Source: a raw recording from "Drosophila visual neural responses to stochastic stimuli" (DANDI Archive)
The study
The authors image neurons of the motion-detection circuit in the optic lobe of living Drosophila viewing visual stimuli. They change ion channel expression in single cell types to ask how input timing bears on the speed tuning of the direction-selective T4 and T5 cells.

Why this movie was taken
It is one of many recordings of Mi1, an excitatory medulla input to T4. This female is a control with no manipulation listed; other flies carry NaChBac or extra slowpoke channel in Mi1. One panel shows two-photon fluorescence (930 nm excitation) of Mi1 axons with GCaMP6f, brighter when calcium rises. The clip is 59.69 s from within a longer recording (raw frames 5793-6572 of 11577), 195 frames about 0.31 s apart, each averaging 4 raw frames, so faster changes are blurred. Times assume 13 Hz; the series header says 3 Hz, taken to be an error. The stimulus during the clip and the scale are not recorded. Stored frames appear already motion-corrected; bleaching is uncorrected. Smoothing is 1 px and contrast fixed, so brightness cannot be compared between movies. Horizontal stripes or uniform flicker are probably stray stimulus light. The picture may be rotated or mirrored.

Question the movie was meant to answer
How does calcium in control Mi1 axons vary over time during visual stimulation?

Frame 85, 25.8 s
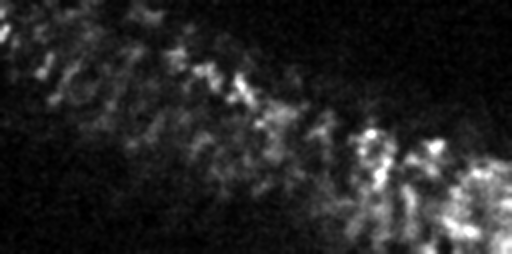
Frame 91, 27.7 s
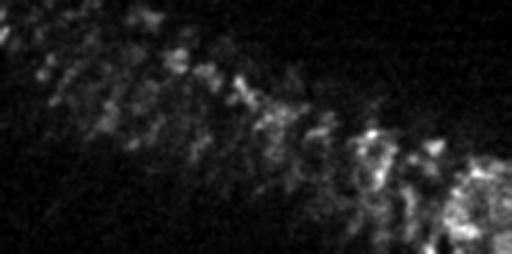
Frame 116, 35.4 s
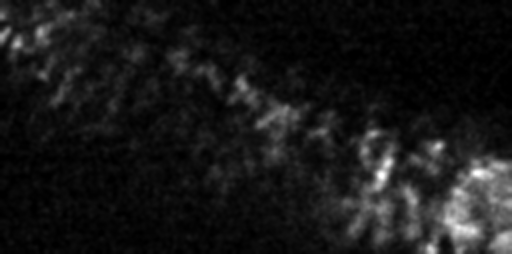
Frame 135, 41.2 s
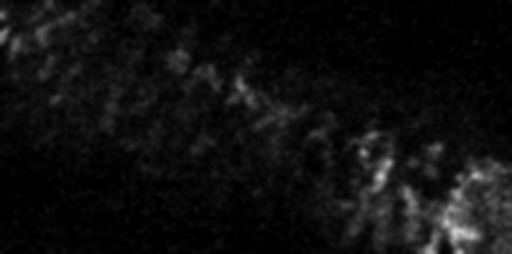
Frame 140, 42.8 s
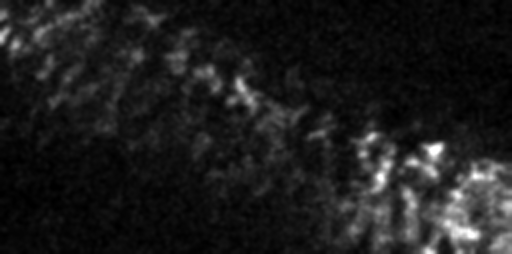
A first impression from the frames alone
Far-edge patches move opposite to the row and swap with their immediate neighbours. The outermost patches are bright at 22.2-25.5 s while the mid-row is weak, and they dim as the row jumps at 25.8 s. At 33.8 s the patches just inward are bright and the outermost are not. The edge is again bright at 44.9 s while the row is low, and it brightens at the 53.8 s low. If this is calcium, these may be Mi1 cells seeing different light. They could also be driven oppositely: other work describes antagonistic surrounds in medulla columnar neurons, so a wide brightening might suppress columns whose centres lie outside it. The patches sit at the field border, so tissue moving in and out of view is the main rival.

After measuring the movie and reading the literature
Edge Mi1 column keeps its own calcium rhythm
At the edge of one fly's imaged row of visual neurons, one pair of spots brightens and dims on its own schedule, neither reliably opposite to the row nor swapping with its neighbours, and the reason is untested because the stimulus was not stored.

The decisive tests cannot be run: the stimulus, receptive-field maps, a structural marker and the full-rate frames are all missing. What follows separates what is seen from what is inferred.

Mi1 neurons repeat once per visual column, so this view shows many cells, each looking at its own patch of the scene (established knowledge). In this control fly most columns move together: the median frame-difference correlation with the common signal is 0.69. Of 79 bright spots only two fall below 0.1, and both are the border patches the reader picked.

The named frames are right. The border pair is at 1.97 times its mean at 22.2-25.5 s with the row at 0.73, and drops as the row jumps at 25.8 s. The inner pair reaches about three times its mean near 34 s with the border pair at 0.85.

The general description does not hold. The border pair falls at 6 of 9 row jumps and rises at 7 of 15 row drops; it is bright together with the row at 45.5 and 55.7 s. It does not swap with the inner pair (r=+0.12), although the reader's window alone gives -0.23. A weak opposition to the row remains: r=-0.26, similar in both halves, two-sided p=0.042 after selection. The fast slope is -0.055 with a confidence interval spanning zero. An injected opposition of 0.3 would have been found with 80% power, one of 0.2 with only 33%. So strong prompt suppression is unlikely and weak suppression is open.

In-plane sliding at the border is too small: measured offsets predict 2.6-2.7% variation against 46% seen, though shift terms explain 7-11% of variance. Axial motion is untested. Averaging four frames could hide faster opposition but not create episodes lasting seconds.

I infer that each pair is one column and that the border one receives different light. Control rec_15982606 gives a parallel away from any border: middle columns respond out of phase with both ends, then sit uncoupled while the ends flicker together. There, 19 of 75 spots are uncoupled in still frames, all interior. Blocks like this occur in 3 of 5 other movies, but two of those carry NaChBac, which might itself matter, and a convincing opposed edge patch occurs in none.

The nearest paper opened maps Mi1 receptive fields cell by cell and cites known surround inhibition. The source paper could not be opened. What is left as new is one uncoupled column in one clip, which is probably ordinary retinotopy.

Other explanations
(1) Antagonistic surround (wide brightening suppresses A): about 12%, untested. For: the 25.8 s fall; 6 of 9 falls at row jumps; r=-0.26 in both halves; A is 1.26 in row lows and 0.91 in highs. Against: 7 of 15 rises at row drops, fast slope -0.055 (CI -0.21 to +0.15), co-brightening at 45.5 and 55.7 s. Injected opposition of 0.3 of the row signal would have been detected with 80% power and 0.5 with 100%, but 0.2 with only 33%, so weak suppression is not excluded.

(2) In-plane motion at the border: under 5%. Measured offsets (SD about 0.7 px, maximum about 2.3 px) applied to the mean image predict an A CV of 0.026-0.027 against 0.46 measured. Against my dismissal: shift terms do explain 7-11% of A variance.

(3) Axial motion: about 8%. Cannot be tested without a marker; inner columns a few pixels away do not follow A.

(4) Spontaneous or state-dependent activity, or a different labelled cell at the edge: about 10%, untested.

(5) Shot noise, saturation, bleaching, duplicates: not the cause. A's two patches agree at 0.95; 0.03% of pixels saturated; smallest frame difference 4.55 grey levels; first and last 30-frame means 7.52 and 7.59.

PROCESSING: averaging 4 raw frames (0.31 s) and 1 px smoothing cannot create the seconds-long A episodes, but can hide opposition faster than 0.3 s. The single plane and crop cut A at the border, so its full shape is unknown. The 60 s excerpt holds only 9 large row jumps. The already applied motion correction cannot be undone.

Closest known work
Nearest: PMC13211874 (opened, passages). Same: Mi1 with GCaMP6f under two-photon, responses to full-field flashes, cell-by-cell receptive fields from 5-degree ternary noise bars; cites Arenz 2017 and others for inhibitory centre-surround organisation of lamina and medulla neurons. Differs: averaged, aligned receptive fields and C2 silencing; no edge column compared with a row. Left as new: only the description of one uncoupled edge column in one clip.

PMC6823504 (opened, passages). Same: Mi1 two-photon at about 13 Hz, stochastic stimulus on a panoramic screen, ROIs treated as different cells. Differs: ArcLight and iGluSnFR, full-field stimulus.

PMC11450186 (opened, passages). Same: spatially pooled luminance shapes medulla responses. Differs: Tm1/Tm9 and divisive gain control.

PMC6079023 (not opened; abstract): Mi1 calcium in layers 8-10 falls when L1 is activated optogenetically, so Mi1 signals can be driven down; not a surround test.

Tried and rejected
Swap of A and BC: rejected for the whole clip; the chosen window alone gives -0.23.
Border motion: simulated from measured offsets, too small.
One-event explanation of r: without 20.9-26.2 s r is still -0.196, so the weak opposition is not wholly one event.
Negative pairs being special to this edge: rejected; r<-0.2 in 17.5% of pairs 160-300 px apart in rec_15982606 and 22% of pairs beyond 300 px in rec_15982341, though the latter dims from 9.5 to 5.8 and is partly drift.
Motion jitter as the cause of uncoupled blocks elsewhere: retested on still frames, counts hold (17 to 19, 11 to 11, 19 to 21). Predicted motion CV is 0.05-0.08 of measured CV in uncoupled spots.
Positive controls: BC and DE follow the row by the same measure (slopes 0.73 and 1.09).
Could not be run: receptive-field mapping, regression on the true stimulus, a structural marker, full-rate raw frames.
Correction: an unsupported paper id in my first draft was removed.

